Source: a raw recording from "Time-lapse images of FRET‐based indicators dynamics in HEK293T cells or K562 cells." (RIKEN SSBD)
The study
Clustered protocadherins are cell-surface adhesion proteins involved in neuronal self-recognition. Two separately transfected live human HEK293T populations were mixed and imaged 24 h later (Olympus FV1000 confocal, 60x). One expresses mouse protocadherin γB2 with the donor mTurquoise2 in extracellular domain EC1; the other, γB2 with the acceptor Venus in EC5. Both lack the intracellular domain and have the original (pre-optimization) linkers.

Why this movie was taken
It is one of several close-ups of single donor-acceptor contacts, collected to compare original with optimized linkers and matched with mismatched protocadherin pairs. Top, cyan: donor (405 nm excitation). Bottom, yellow: acceptor excited directly at 515 nm, not a FRET channel. Both panels show the same 27.6 x 7.2 µm field. 60 frames, about 1.06 s apart, 0 to 62.5 s. Between frames 10 (9.5 s) and 11 (10.6 s) a brief full-power 515 nm pulse was aimed at an undrawn 2.8 µm circle, about 87% from the left and 65% from the top of each panel, to bleach Venus. In this assay, donor brightening there would indicate FRET. Single plane, lightly smoothed, enlarged 3x (0.046 µm per pixel; raw 0.138); fixed linear contrast per channel, no drift or fading correction. Temperature unknown.

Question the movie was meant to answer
Does donor or acceptor signal change at the targeted spot after the pulse, compared with the rest of the contact, and how does it behave afterwards?

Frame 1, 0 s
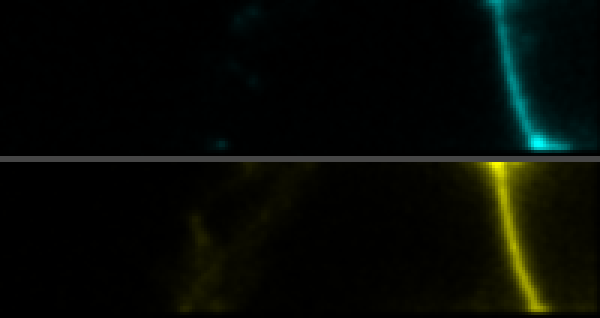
Two HEK293T cells are joined by a contact built from γB2 protocadherin, one cell supplying the mTurquoise2 version and the other the Venus version. In clustered protocadherins generally, matching molecules on facing membranes bind antiparallel through EC1-EC4, and partners within one membrane pair near EC5-EC6, so molecules become trapped in a zipper-like lattice. Antiparallel binding should bring the donor on EC1 close to the acceptor on EC5 of the opposing molecule. Deleting the intracellular domain removes cytoplasmic signalling and, in other work, improves surface delivery.

Both proteins are already concentrated in the same thin, curved junction, with little signal in the adjoining cytoplasm, as expected if trans binding gathers them there. Enrichment is uneven: mTurquoise2 is densest at the lower end, where a short arm runs off to the right, and Venus at the upper end, perhaps from membrane folds or extra unpaired protein. The donor cell probably lies on the right. Faint donor puncta and Venus-bearing membrane far to the left are separate from this contact.

Overlap at this resolution does not prove nanometre proximity. The coming pulse, aimed at the junction's lower half, tests that: destroying Venus should brighten mTurquoise2 locally if energy transfer is quenching it. Venus refilling would report mobility.

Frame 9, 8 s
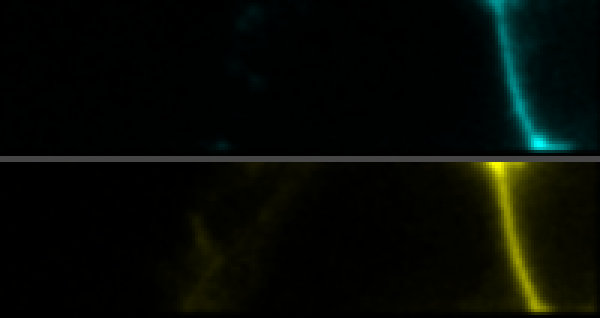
The junction holds steady before the pulse: over 8 s its curve stays in place, mTurquoise2 remains densest at the lower corner and along its short arm, and Venus remains densest at the upper end. The cells are neither extending nor peeling apart this contact on a scale of seconds, as expected for an adhesion that has probably had hours to mature.

A constant pattern does not show that the individual γB2 molecules are still. They could be locked in the lattice, or exchanging with neighbours at balanced rates, and uniform labelling cannot separate the two. What persists is the uneven enrichment, so neither protein evens out along the junction in this time.

mTurquoise2 holds its brightness to within about 2%, whereas Venus already fades by roughly 5-7% along the contact, most simply because routine scanning bleaches it. Later slow Venus losses must therefore be judged against this fading, but a sharp local change after the pulse could still be attributed to it. The faint membrane and puncta far to the left vary only slightly, within flicker or small focus shifts.

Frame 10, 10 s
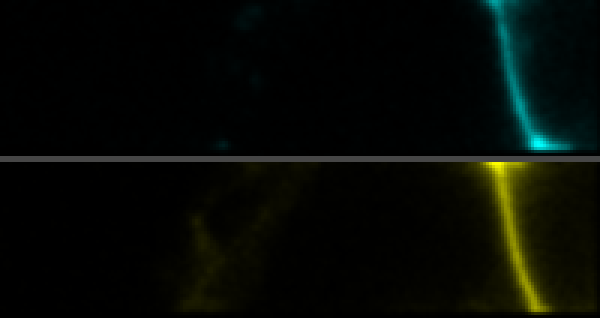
The junction has not visibly changed. Venus is still continuous through the lower half, where the pulse is aimed, and shows no local gap, so this is almost certainly the last view before bleaching (9.5 s, rounded to 10 s). mTurquoise2 keeps its dense lower corner and short arm, and Venus keeps its dense upper end. The slight differences at those ends and in the faint distant membrane and puncta are no larger than the earlier flicker.

This frame therefore gives the baseline. Any γB2 pairs close enough for energy transfer should still have their acceptor, with their donor partly quenched, but the donor's brightness alone cannot show whether that is happening. The targeted stretch is useful for the test because both proteins are present there at moderate, fairly even density, whereas the much brighter donor corner lies just below it and could mask a small rise if the contact shifted.

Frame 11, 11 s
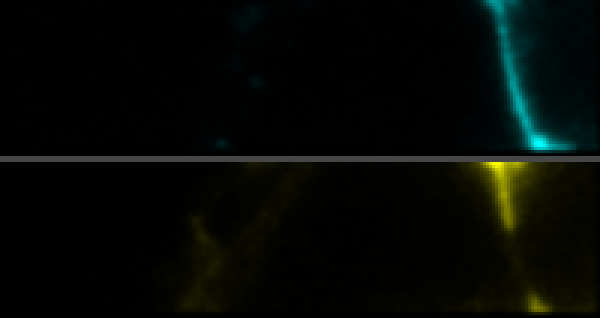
The pulse has destroyed about 90% of the Venus fluorescence along a stretch of roughly 3 µm in the lower half of the junction, but the adhesion itself is intact: mTurquoise2 still runs unbroken along the same curve. The Venus-tagged γB2 is therefore probably still there, paired but dark, with a faint trace of unbleached Venus remaining.

Both edges of the gap are abrupt, each rising over a few tenths of a micrometre to bright Venus above and a partly bleached, surviving patch at the lower corner. Freely diffusing membrane proteins would often blur such edges over about a second, so this hints that γB2 is held in place, probably by the trans lattice. Later frames must test that.

Along the bleached stretch, mTurquoise2 brightens by about 19%, more than ten times its earlier frame-to-frame variation, while the upper contact stays level. The rise appears in one step and only where Venus was lost, as expected if nearby Venus had been quenching the donor, and so fits antiparallel γB2 pairing across the cells. If all of it is dequenching, energy transfer averaged about 16%. Part could be an effect of the pulse on the donor itself: in other work CFP and Cerulean expressed alone brightened by 10-15% after YFP-wavelength light (PMC3072413).

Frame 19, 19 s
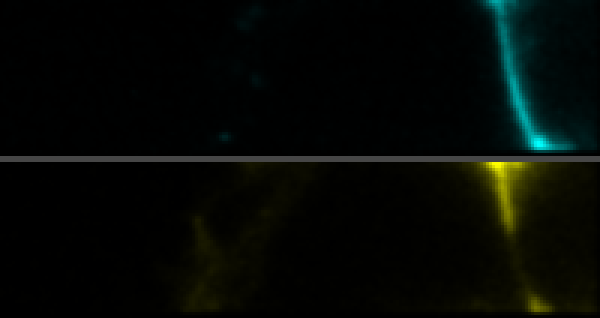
The junction keeps its bleached gap for nearly 9 s after the pulse, so most Venus-tagged γB2 is not exchanging quickly along the contact. Bright Venus still ends within about half a micrometre above the gap, and the lower patch stays separate. A freely diffusing membrane protein would typically spread a micrometre or more in this time and largely fill a 2.8 µm zone, so the earlier hint of restraint is now stronger. Trapping in the trans lattice is the likely cause, although crowding could contribute.

The faint Venus trace in the middle of the gap gains only about 3% of the original signal, within some 3 s of the pulse, and then stays level near 12%; just inside the upper edge it gains slightly more, and that edge softens by about 0.1 µm. A small mobile pool, perhaps unpaired γB2, may have entered, but reversible recovery of Venus from a dark state would also be this quick and this limited.

mTurquoise2 remains 18-20% brighter than before the pulse along the bleached stretch, while the upper contact is unchanged. A local rise that persists is what lasting loss of the acceptor predicts, and it rules out flicker; only a donor-alone effect of the pulse still competes with FRET.

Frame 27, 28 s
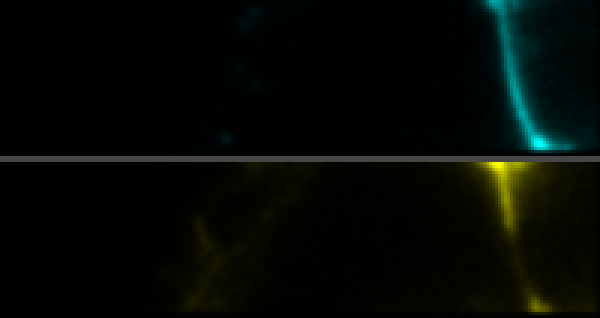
The junction still holds most of its bleached Venus-γB2 in place, now about 17 s after the pulse. Bright Venus still ends abruptly above the gap, and the lower patch remains distinct. The thin trace through the middle of the gap stays near 12% of its original brightness, so after the first few seconds no further mobile pool is arriving there.

A membrane protein diffusing at even 0.1 µm²/s would typically travel nearly 2 µm in this time, enough to blur that edge strongly. γB2 therefore behaves as if restrained, probably by many linked trans and cis bonds. Because the bleaching beam probably also darkened the contact above and below this plane, nearby replacements may be scarce, which would slow filling too.

mTurquoise2 stays about 18% above its starting level along the gap while the upper contact stays level. If this is FRET release, few unquenched donors have swapped with quenched neighbours or met fresh acceptor. Unbleached donor cannot reveal its own mobility directly.

The membranes are meanwhile rearranging at the contact's upper end: a side branch on the donor-rich side, only a shoulder at first, now stands apart as a second ridge in mTurquoise2 and Venus. It lies well away from the pulse.

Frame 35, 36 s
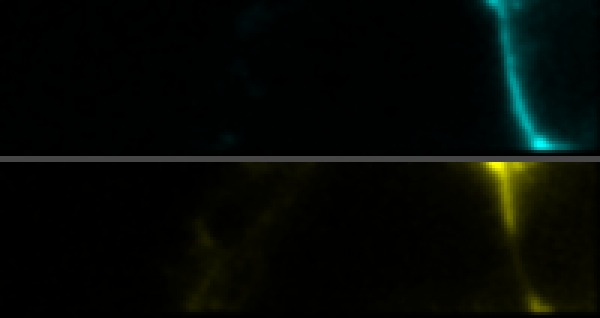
The bleached part of the junction has not visibly changed since 28 s: about 26 s after the pulse, Venus-γB2 still leaves the same gap between the upper contact and the lower patch, and the thin trace across it does not strengthen. Because the upper edge has blurred by less than about half a micrometre, most of this protein diffuses no faster than a few thousandths of a µm²/s, far slower than typical free membrane proteins. Because the intracellular domain is missing, direct anchoring to the cytoskeleton through it cannot explain this, which favours restraint by the extracellular bonds. In other HEK293 contacts, the related γB4 without its intracellular domain forms an ordered zigzag array between the membranes (PMC11830823), a structure that could hold molecules this firmly.

mTurquoise2 stays continuous and still about 18-19% brighter along the bleached stretch than before the pulse, with the upper contact level, so the rise is lasting and local as FRET release predicts.

The upper contact has leaned about 0.15 µm toward the donor-rich side while the bleached stretch stays put, and the faint distant membrane and puncta have crept the same way by about 0.2 µm. The cells are therefore probably moving or tilting slowly.

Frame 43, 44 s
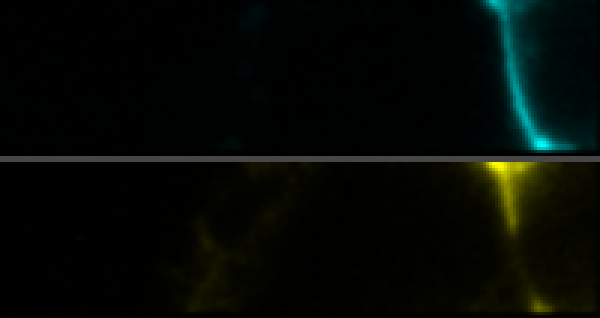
The junction still holds most of its Venus-γB2 where it was, now about 34 s after the pulse: the upper Venus still ends abruptly, and the gap below it has not filled. Any mobile fraction should have had more time to enter, so the lack of further filling points to a largely immobile population rather than one that is merely slow to start recovering.

The surviving Venus patch at the lower corner has been dimming steadily since the pulse, from about 70% of its original brightness to just over half, while the upper contact has lost only about a tenth in the same time. Fading under scanning explains part of this. Exchange with bleached neighbours could add the rest, but the adjoining gap does not brighten; a slow shift in focus is as likely, and fading could hide a very slow recovery.

mTurquoise2 remains about 17% above its starting level through the gap, so the donor side of the adhesion persists and the rise has barely relaxed, as expected if the lost acceptors are not being replaced. The upper contact has now leaned about 0.2 µm toward the donor-rich side, with its side branch brighter and farther out.

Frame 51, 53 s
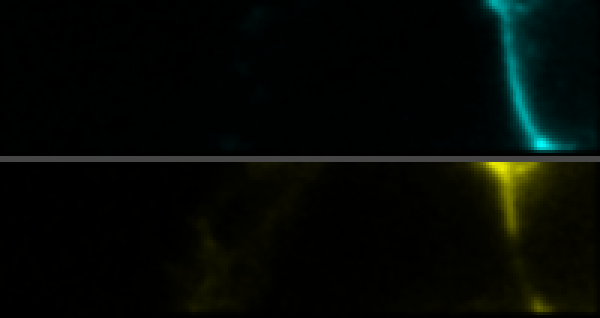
The contact's upper end is opening: by about 43 s after the pulse its side branch diverges clearly from the main line in both mTurquoise2 and Venus, and the upper contact has leaned about 0.25 µm toward the donor-rich side while the lower half has barely moved. The membranes may be parting there, or a fold may be turning into the plane. Because both proteins mark the branch, it probably carries membrane from both cells.

The bleached stretch does not take part. The Venus-γB2 edge above the gap is still abrupt and the thin trace across it is no stronger, so most of this protein has stayed put even as the membrane above it moves. The surviving Venus patch at the lower corner keeps dimming, to about half its original brightness, faster than the upper contact fades.

mTurquoise2 remains continuous along the curve and about 16% above its starting level in the gap, against a few percent in the upper contact, so the local rise persists.

Restraint by the trans lattice is still an inference. Free Venus-bearing membrane away from the contact was not bleached, so this movie cannot show whether γB2 moves faster where it has no partner across the gap between cells.

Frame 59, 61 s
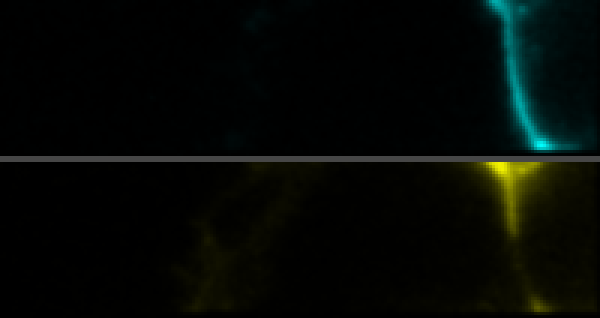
The bleached stretch of the junction ends this interval much as it began: about 51 s after the pulse, most Venus-γB2 still has not refilled it, and the upper Venus still stops abruptly. Most of the protein is therefore effectively immobile along the contact on a one-minute scale, probably held by linked trans and cis bonds. Any quickly exchanging fraction must be small, limited to the faint trace across the gap and a slight softening of its upper edge.

The surviving Venus patch at the lower corner is weaker again, at about 45% of its original brightness. Fading plus a focus change remains likelier than exchange, because the neighbouring gap has not brightened.

mTurquoise2 still runs unbroken along the contact, about 15% above its starting level where Venus was bleached and about 4% above it in the upper contact. The excess over the upper contact has thus slipped from roughly 20% to 12-13%, through slow donor fading, movement or limited exchange. A rise that began with the pulse and stayed local fits FRET between facing γB2 molecules; proof needs a donor-only or mismatched contact given the same pulse.

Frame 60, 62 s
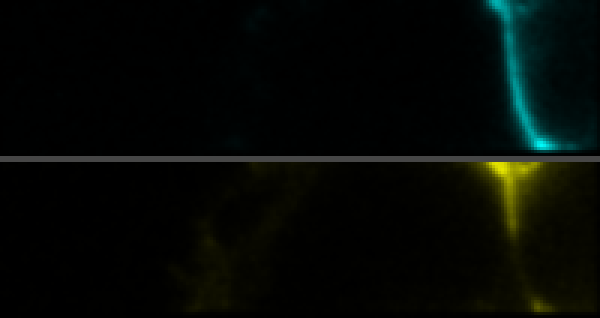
The junction did not visibly change in this last second. Now about 52 s after the pulse, Venus-γB2 still stops abruptly above the bleached stretch, a weak trace still crosses it, and the small differences in the trace and the distant membrane are within flicker.

For the acceptor, the answer is clear: Venus fell to about 10% locally and has barely recovered, so most γB2 on that cell's side does not exchange along the contact within a minute. A lattice of trans and cis bonds probably restrains it, since the intracellular domain is absent, but crowding has not been excluded.

For the donor, the change is also clear: mTurquoise2 stepped up by about 19% in the bleached stretch alone and is still about 15% above its starting level, which fits lasting release from FRET between facing molecules. Its cause is less certain, because intense yellow-excitation light can brighten some cyan proteins by itself. Whether the original linkers limit the signal cannot be judged from this contact alone, without the optimized and mismatched pairs.

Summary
Two HEK293T cells adhere through γB2 protocadherin, with mTurquoise2 molecules on one side and Venus molecules on the other. Antiparallel trans bonds between the cells, linked by cis bonds within each membrane, probably trap both proteins in the narrow contact, where they are already concentrated at 0 s. From 0 to 9.5 s, before the pulse, this distribution is steady, apart from Venus fading by several percent under scanning.

At 10.6 s about 90% of Venus has been destroyed along roughly 3 µm of the lower half, leaving bright Venus above and a dimmed patch at the lower corner. mTurquoise2 runs unbroken through the gap and brightens there by about 19%. A faint Venus trace gains about 3% of the original signal by 13 s but grows no further, and the gap remains at 62 s. Most Venus-γB2 is therefore immobile along the contact for about 52 s.

Meanwhile the upper contact leans about 0.3 µm toward the donor-rich side and its end opens into a fork. The bleached stretch moves less than 0.1 µm, so uniform in-plane drift cannot explain this; tilting, focus change or real cell movement could.

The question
The movie answers it for both signals. For the acceptor, Venus drops at the target between 9.5 and 10.6 s, the upper contact stays bright, and the gap barely refills at 19, 28, 53 or 62 s.

For the donor, mTurquoise2 steps up by about 19% in the same interval, more than ten times its earlier variation, and only where Venus was lost. The upper contact stays level until about 45 s and ends about 4% brighter, while the gap ends about 15% brighter. This local, lasting rise is what FRET predicts, at an average efficiency near 16%. It does not exclude a pulse effect on the donor alone: CFP and Cerulean without an acceptor can brighten by 10-15% after YFP-wavelength light (PMC3072413), and mTurquoise2 was not tested there. Two sister contacts with original linkers rise by 15-18%, but three with optimized linkers rise by 38-49%. Donor photoactivation alone would not readily explain that difference, so FRET is likely. A donor-only or mismatched contact is still needed.

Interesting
1. The contact's upper end opens into a fork. A side branch is only a shoulder at 0 s, separates by about 28 s and is clearest by 53-62 s, in both Venus and mTurquoise2. The membranes could be parting, or a fold or a third cell could be entering the plane. I am sure of the shape change but not its cause. Z-stacks with a membrane dye would distinguish these.

2. The lower corner's arm is rich in mTurquoise2 with little matching Venus, even before bleaching, and its outer part weakens somewhat. It might be a contact between two donor cells, or unpaired protein on folded membrane. The mismatch is clear; its meaning is a guess. Labelling each population's cytoplasm would show which cells meet there.

3. The upper bleached edge softens only slightly, from about 0.3 to 0.45 µm, mostly in the first 8 s, even as the membrane above it leans. The protein may therefore move with the membrane as one sheet. I am confident of slow exchange, less so of what holds the protein. Bleaching free membrane and trans- or cis-binding mutants would test whether the lattice restrains γB2.

4. The surviving Venus patch at the lower corner dims steadily, from about 70% to 43% of its starting level, while the upper contact falls only from about 90% to 76%. Exchange with dark neighbours or a focus change could cause the excess; a wider field and a z-stack would tell.

